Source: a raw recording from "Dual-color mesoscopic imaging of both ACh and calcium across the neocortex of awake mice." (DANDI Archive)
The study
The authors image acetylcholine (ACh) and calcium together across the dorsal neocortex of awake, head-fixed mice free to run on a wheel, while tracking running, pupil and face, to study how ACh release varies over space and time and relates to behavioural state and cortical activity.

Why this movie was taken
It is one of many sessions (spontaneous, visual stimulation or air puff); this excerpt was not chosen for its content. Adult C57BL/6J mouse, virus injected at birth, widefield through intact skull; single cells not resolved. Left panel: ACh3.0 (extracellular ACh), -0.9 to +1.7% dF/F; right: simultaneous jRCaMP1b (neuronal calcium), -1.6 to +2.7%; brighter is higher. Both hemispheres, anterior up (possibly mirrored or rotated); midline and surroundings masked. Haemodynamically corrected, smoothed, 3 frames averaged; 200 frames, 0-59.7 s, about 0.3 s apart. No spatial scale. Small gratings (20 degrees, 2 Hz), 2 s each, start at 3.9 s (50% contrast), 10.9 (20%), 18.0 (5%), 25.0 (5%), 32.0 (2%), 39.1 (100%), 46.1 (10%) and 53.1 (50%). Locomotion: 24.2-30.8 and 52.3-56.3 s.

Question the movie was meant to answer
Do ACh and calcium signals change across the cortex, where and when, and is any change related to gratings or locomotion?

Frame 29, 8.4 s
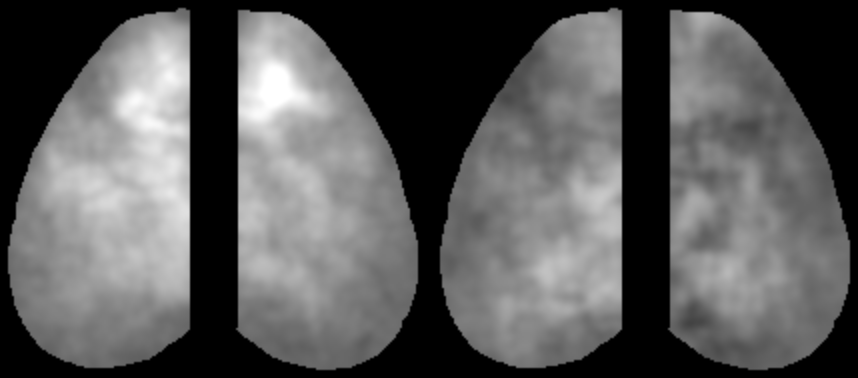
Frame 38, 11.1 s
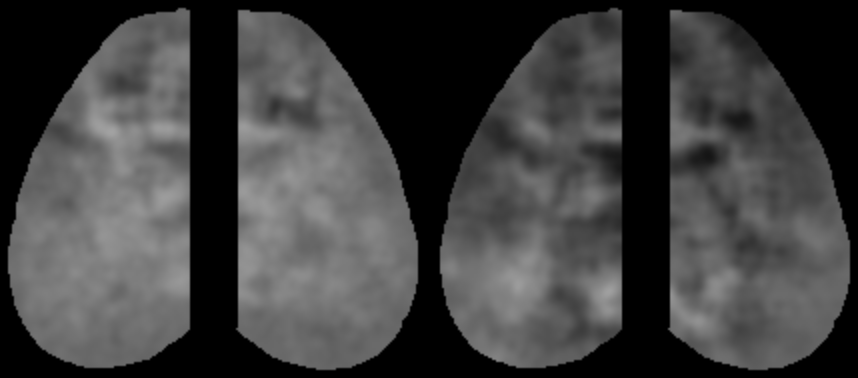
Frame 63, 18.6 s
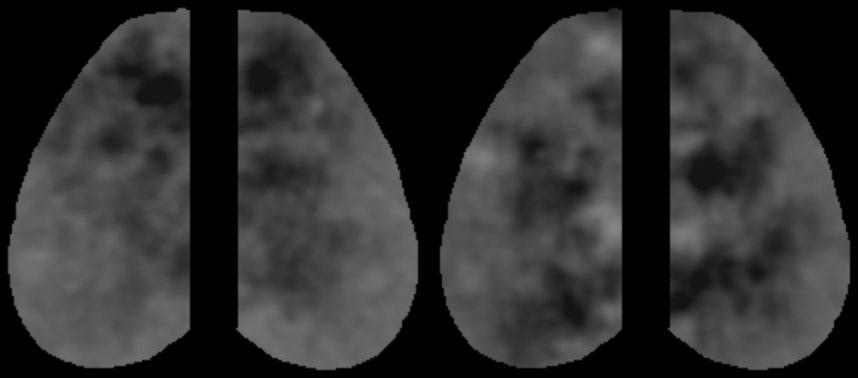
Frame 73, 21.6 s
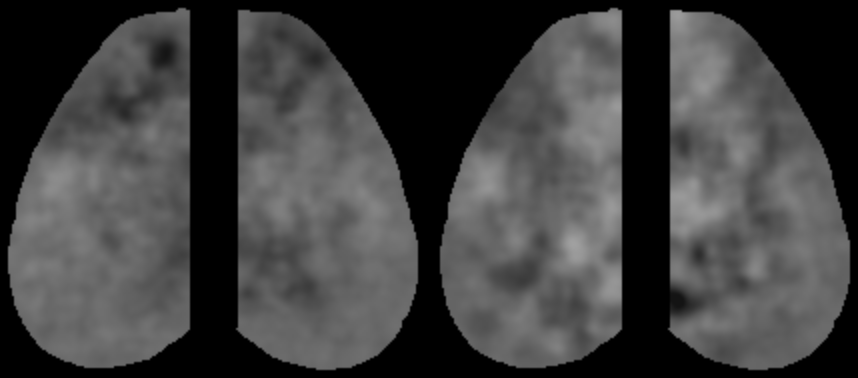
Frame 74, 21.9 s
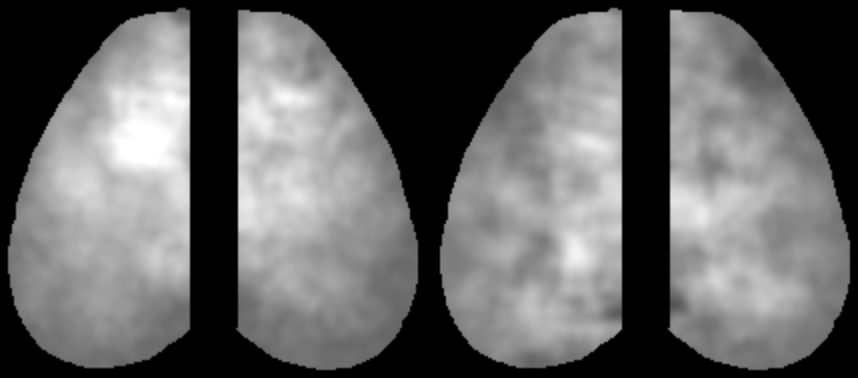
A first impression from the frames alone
ACh pulses may form two classes, frontal-dominant and broad central, with different calcium partners. Seen in frames: at 39.9 s, and late in both runs (30.6, 54.3 s), ACh is concentrated frontally. At 46.8, 49.2 and 52.5 s it is broad and strong centrally. Broad pulses come with central and posterior calcium. Frontal-dominant ones come with frontal calcium (39.9 s), falling calcium (42.9 s per the notes) or other calcium maps. Some pulses are mixed, for example 8.4 s. The notes describe order and persistence but not event classes. Inference: at least two groups of cholinergic inputs could be recruited separately or in sequence, the broad one at state transitions and the frontal one in sustained or alerting states.

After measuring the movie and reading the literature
Running leaves acetylcholine high frontally; two pulse classes unproven
In awake mice, acetylcholine often rises over much of the cortex when running starts and then stays high mainly at the front, while brief surges outside running form one graded mixture and not two proven kinds.

The test that would settle the claim, the same maps with an acetylcholine (ACh)-insensitive sensor, cannot be run here; and the test that could be run, for two classes of pulse, came out against it. In this movie 17 pulses, and across six movies 85 non-running pulses, fit one graded group better than two; all 100 pulses tie, and favour one group after centring each movie. Two movies alone favour two groups, and simulation shows that closely spaced classes would be missed. Discrete classes are therefore unproven, not excluded.

What the reader saw is there. Frontal and central ACh were 1.46 and 0.87% at 39.9 s, 0.74 and 0.07% at 54.3 s, but 0.48 and 0.84% at 49.2 s. Two of the three frontal examples, at 30.6 and 54.3 s, are sustained levels late in running and not pulses. The third, at 39.9 s, occurs without running; it is one event at the end of a continuous range.

A frontal-versus-central mode recurs in six of six movies from three mice. Smooth imaging data commonly give such gradients, so it alone does not show two inputs.

Running is the clearer source of difference. In 5 of 7 bouts the balance moved toward the front from early to late in the run by more than in any control window outside running. These bouts come from two of three mice; the other two bouts are within chance, including the only bout of the third mouse. Outside running, frontal ACh outlasted central ACh in only 49 of 81 pulses at 0.9 s (p 0.033 pooled), in no single movie significantly. I had proposed lingering after every pulse; that is withdrawn.

Different calcium partners are weakly supported. Pulse by pulse there is no relation in this movie, and 39.9 s lacks frontal-dominant calcium. Frame by frame, frontal ACh and frontal calcium covary modestly (rho 0.25-0.44) in four of six movies and not in grabAM08.

Seen: a shared widespread rise and, in most but not all bouts, sustained frontal ACh during running. Untested: separate cholinergic inputs, alerting, and whether a running-linked blood or motion residue contributes. ACh and calcium share a similar frontal map, though its time courses mostly differ. Averaging to 0.3 s and a one-minute excerpt could hide classes.

The record already announces spatially heterogeneous ACh with motor state; the paper was not readable. The nearest paper opened, PMC10238096, reports a common cholinergic state signal with added heterogeneity in axons. At most a map-level case of that is left as new.

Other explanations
1. Two discrete pulse classes from separable inputs. For: two stable modes; 39.9 s; two movies prefer two components. Against: pooled, non-running and movie-centred sets do not; power is low for close classes. About 0.12.
2. One release signal with regional differences in clearance, expression or sensor saturation. For: frontal autocorrelation at 0.9 s is higher in 5 of 6 movies. Against: outside runs frontal and central decay alike in each movie; lagged central ACh adds little once running is included (R2 0.70 to 0.72 main, 0.91 to 0.91 puff). About 0.1.
3. Haemodynamic residual, brain motion or crosstalk, especially during running. For: ACh PC2 resembles a calcium PC at |r| 0.81-0.95 in all six movies; running changes blood flow; no 395 nm or insensitive-sensor data here. Against: the same map projected on calcium correlates only -0.02 to 0.17 at zero lag in five movies, but 0.55 in rec_16120107; weak correlation does not exclude an artefact confined to the ACh correction. About 0.17.
4. Grating response. Against: pulses occur on and off gratings and the 100% gratings of rec_16120118 give no like frontal pulse (by eye; no formal test). About 0.01.

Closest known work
Nearest opened: PMC10238096 (passages). Same: cholinergic axons over dorsal cortex carry a common state signal plus some heterogeneity and stay active in prolonged movement; it cites Lohani 2022 for heterogeneity during locomotion and warns that apparent decorrelation can reflect measurement limits. Different: single axons, no frontal/central maps. Left as new at most: the two map modes and the size of the frontal shift in 5 of 7 bouts, if the source paper does not already show them.
PMC13251989 (passages): prefrontal ACh mostly explained by arousal and movement; photometry and sound, no maps.
PMC10661869 (source paper): could not be opened.
PMC5890115, PMC4837153, PMC7758062 (openings only): topographic cholinergic projections; no release maps.

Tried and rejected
My first draft said that frontal and broad pulses are early and late phases of one pulse. The paired test does not support that outside running, so I withdrew it; the rise in angle after peaks in a check came from selecting still-bright frames. I also withdrew '6 of 7 bouts' for broad-to-frontal: against control windows it is 5 of 7.
Also tried: pulse amplitude as explanation of angle (not significant in five movies; rho -0.75 in rec_16120130); measurement noise (left-right angle rho 0.56, p 0.059 main; 0.67-0.89 in four movies; 0.43, p 0.40 in rec_16120127), so in main some spread may be noise; lagged kernels; clipping; same-map crosstalk.
Could not be run: insensitive-sensor or 395 nm control; full sessions; face and frame-resolution pupil; clustering of held-out full maps by pulse (I clustered a two-region ratio). Many comparisons were made without correction, and calcium p values near 0.04 are weak.
Processing: 3-frame averaging (0.3 s) may merge fast sequences and blur classes; smoothing blurs small foci and the mid-grey range clips few pixels; none creates a bilateral frontal shift tied to running. One-minute excerpts leave few bouts and pulses, and PCA on any spatially smooth data yields gradient-like second modes, so PC2 alone is not proof of two inputs. Authors' haemodynamic correction could leave a running-linked residue. A check used a grey floor of 28 instead of 20; a check corrected it, and PCA is unaffected.

